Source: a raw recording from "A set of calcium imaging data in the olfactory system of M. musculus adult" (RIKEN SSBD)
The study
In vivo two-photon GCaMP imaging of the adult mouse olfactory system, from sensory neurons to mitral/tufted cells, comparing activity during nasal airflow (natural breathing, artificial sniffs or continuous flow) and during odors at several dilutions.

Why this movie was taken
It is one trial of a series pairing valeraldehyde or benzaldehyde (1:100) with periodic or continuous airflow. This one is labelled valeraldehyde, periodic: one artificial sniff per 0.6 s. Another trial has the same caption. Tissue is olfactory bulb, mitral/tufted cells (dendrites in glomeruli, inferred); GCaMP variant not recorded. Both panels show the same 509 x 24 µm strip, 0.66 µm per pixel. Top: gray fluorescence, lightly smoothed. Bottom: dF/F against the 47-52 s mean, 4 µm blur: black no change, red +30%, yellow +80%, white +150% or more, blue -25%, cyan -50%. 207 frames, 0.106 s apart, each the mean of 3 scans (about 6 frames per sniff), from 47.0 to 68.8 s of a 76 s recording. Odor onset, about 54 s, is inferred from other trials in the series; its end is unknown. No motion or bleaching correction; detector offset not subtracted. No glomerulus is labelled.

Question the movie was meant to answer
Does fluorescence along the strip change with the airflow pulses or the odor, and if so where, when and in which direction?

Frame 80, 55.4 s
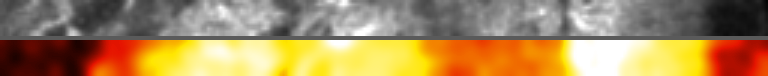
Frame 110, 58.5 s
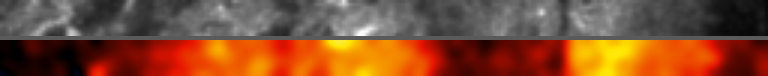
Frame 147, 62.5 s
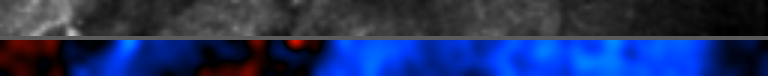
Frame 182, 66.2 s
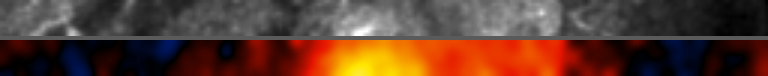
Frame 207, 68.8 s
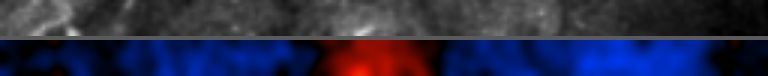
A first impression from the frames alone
The depth of the post-odor silence roughly tracks how strongly airflow drove each region before odor, so it may be lost airflow input rather than added inhibition. Seen: after the odor pulses stop, the near glomerulus sits at about -50%, the central patch near -40%, tufts beyond the gap at -30 to -35%, the left-of-centre patch near -10%, and the left end does not fall. At 60.7 s the near glomerulus is already clearly below its mean while its neighbours are close to theirs. It had the largest pre-odor sniff swing and the smallest odor dF/F among the main regions, so suppression depth follows the airflow swing better than the size of odor excitation. Inference: the silence may expose a floor without airflow drive, with sensory neurons temporarily unable to signal airflow after odor. In other work, mechanical and odor responses share the cAMP cascade, so odor adaptation could disable both. The left-of-centre patch is a partial exception: its pre-odor swing resembled that beyond the gap, yet it fell little and kept pulsing weakly.

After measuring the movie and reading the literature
After odor, two glomeruli sink to fixed floors
After a strong odor ends, parts of the mouse olfactory bulb go dim for seconds, and the two regions that followed the sniffs most strongly beforehand fall furthest, each reaching nearly the same low brightness in all six recordings of this one field; why they go dim is untested.

What is not known comes first. No movie here shows the tissue without airflow, and none images sensory axons, so the cause of the post-odor silence is untested. The claim that its depth follows airflow drive everywhere also failed a leave-out test.

Each sniff of clean air brightens these presumed mitral/tufted dendrites, odor brightens them more, and when odor stops they go dark for one to several seconds. The reader's numbers are close to right: the near glomerulus falls 46%, the central patch 34%, far regions 24-28%, left-centre 11%, the left end not at all. Across all regions, depth follows pre-odor swing rather than odor response in 4 of 4 periodic trials (column r 0.91-0.96 against -0.19 to 0.05), also without dividing by baseline.

But this rests on about six regions in one field, and mostly on two. Remove the near and central regions and the relation disappears in both valeraldehyde trials (r 0.04, 0.03, n=4), though it persists in both benzaldehyde trials (0.83, 0.94). In both continuous-airflow trials the same regions fall silent without any sniff rhythm, and depth follows odor response instead (0.91).

The firmer finding is narrower. In 2 of 6 responsive regions, near and central, brightness falls to nearly the same level in 6 of 6 trials, across two odors and two airflow modes: near 1.49-1.59 black-level units from baselines of 2.11-3.19, central 1.66-1.78 from 2.18-2.77. Their sniff troughs and late levels do not show this constancy, and three estimates of black level agree. Two far regions look similar but do not pass that control; left-centre and the left tuft show no floor. The estimate assumes one detector black level for all files, and the left end shows that focus or field differed between them.

A floor would explain why the strongly airflow-driven regions dip most: they have most to lose. It does not favour lost input over inhibition, since silenced cells would reach it either way. Odor identity matters too: far regions lose nearly all rhythm after valeraldehyde but the first keeps more than half after benzaldehyde, and mean and rhythm recover separately in some places.

The nearest paper opened, PMC8059884, found that suppressed mitral/tufted calcium usually accompanies reduced glutamate, which suits lost drive; bulbar adaptation is also reported (PMC8474650). What remains new is the fixed floor in two regions and its link to airflow swing. The probable source paper could not be read. I rate this a modest new case of a known kind.

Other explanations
1. Bulbar inhibition strong enough to silence cells, alone 25%. For: reaches the same floor; duration depends on odor (far regions silent about 3 s after valeraldehyde, under 1 s after benzaldehyde); outside the near glomerulus, depth also rises with odor response. Against: none decisive. Not excluded.

2. Airflow-specific loss (odor disables the mechanical response), as sole cause 15%. For: rhythm falls with the mean and both recover over seconds. Against: silence also occurs under continuous air with no rhythm (near -0.29, -0.33), although continuous air may still drive neurons; left-centre mean recovers while rhythm stays at about half to three-quarters, and far rhythm exceeds baseline while its mean is still low.

3. Shared responsiveness or expression: some regions change more in every respect, 20% as main cause of the spatial correlation. For: in continuous trials depth, odor response and the other trials' swing covary. Against: absolute units keep the periodic relation.

4. Two-region effect: the correlation is driven by the near and central regions and says little about glomeruli in general. For valeraldehyde this is what the leave-out test shows.

5. Airflow stopped at odor offset, 5%. No flow trace. Against: left-centre keeps pulsing at about half amplitude, and far regions pulse early after benzaldehyde.

6. Motion, focus or bleaching within a trial, under 3%: left end unchanged, sub-second fall with recovery, repeat r 0.99 and 0.97.

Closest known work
Nearest opened: PMC8059884 (passages read). Dual-colour imaging: suppressive M/T calcium responses were nearly always accompanied by suppressed glutamate; OSN adaptation is one offered cause. Same: suppression as lost excitation. Left as new here: a fixed post-odor minimum in two regions across odors and airflow modes, and its link to prior airflow swing.

Also opened (passages):
- PMC8578712: suppressive M/T responses persist under a GABA-B blocker, so presynaptic inhibition of OSNs is largely not the cause; APV+NBQX eliminated them. No airflow comparison in the passages.
- PMC4585128: 30 s odor reduces later glomerular odor responses for minutes, attributed to reduced peripheral input. Tests odor responses, longer times.
- PMC8474650: bulb output adapts beyond its input; 2 of 500 measurements show off-activity then suppression.
- PMC3027679: nasal airflow gives M/T cells respiration-related activity, linked to ORN mechanosensitivity.
- PMC7378796: sniff-locking of OSN and M/T signals.
Not available: PMC2227320, Grosmaitre 2007.

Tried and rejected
Measurements against my reading:
- Depth-swing relation without near and central, valeraldehyde: r 0.04, 0.03 (n=4); columns 0.36, 0.40, with odor stronger at 0.65, 0.58.
- Continuous trials: depth follows odor (0.91); partial swing given odor only 0.40 and 0.14.
- Floor absent in 2 of 6 regions and control not passed in 2 more.
- Left-end brightness differs up to 1.7-fold between files.
- Mean and rhythm recover separately in left-centre and far regions.
- Predicted floor ranges -0.36 to -0.69 for near with other decay constants or trials.
- Valeraldehyde-benzaldehyde depth difference is not explained by swing or odor differences per column (r 0.33, -0.07).
- Early-minus-late odor response does not predict depth in periodic trials over the responsive columns (-0.31 to -0.06).

Could processing make it? The dF/F display shrinks depths because offset is not subtracted (near -0.46 becomes -0.68 on the gray scale), and shared baselines can couple swing and depth; absolute units keep the relation. The 3-scan average (about 6 frames per sniff) slightly reduces swings everywhere and cannot make regional differences. Per-file gray scaling affects the floor comparison; three black-level estimates agree, but none is a measured offset. The excerpt ends at 68.8 s, so full recovery is unseen. Saturation 0.05%.

Registration: left crop within about 2 px in six movies; mid crop within 1 px in four, failed in both valeraldehyde periodic movies during odor and silence, back within 0.4 px at the end. A last search was refused.

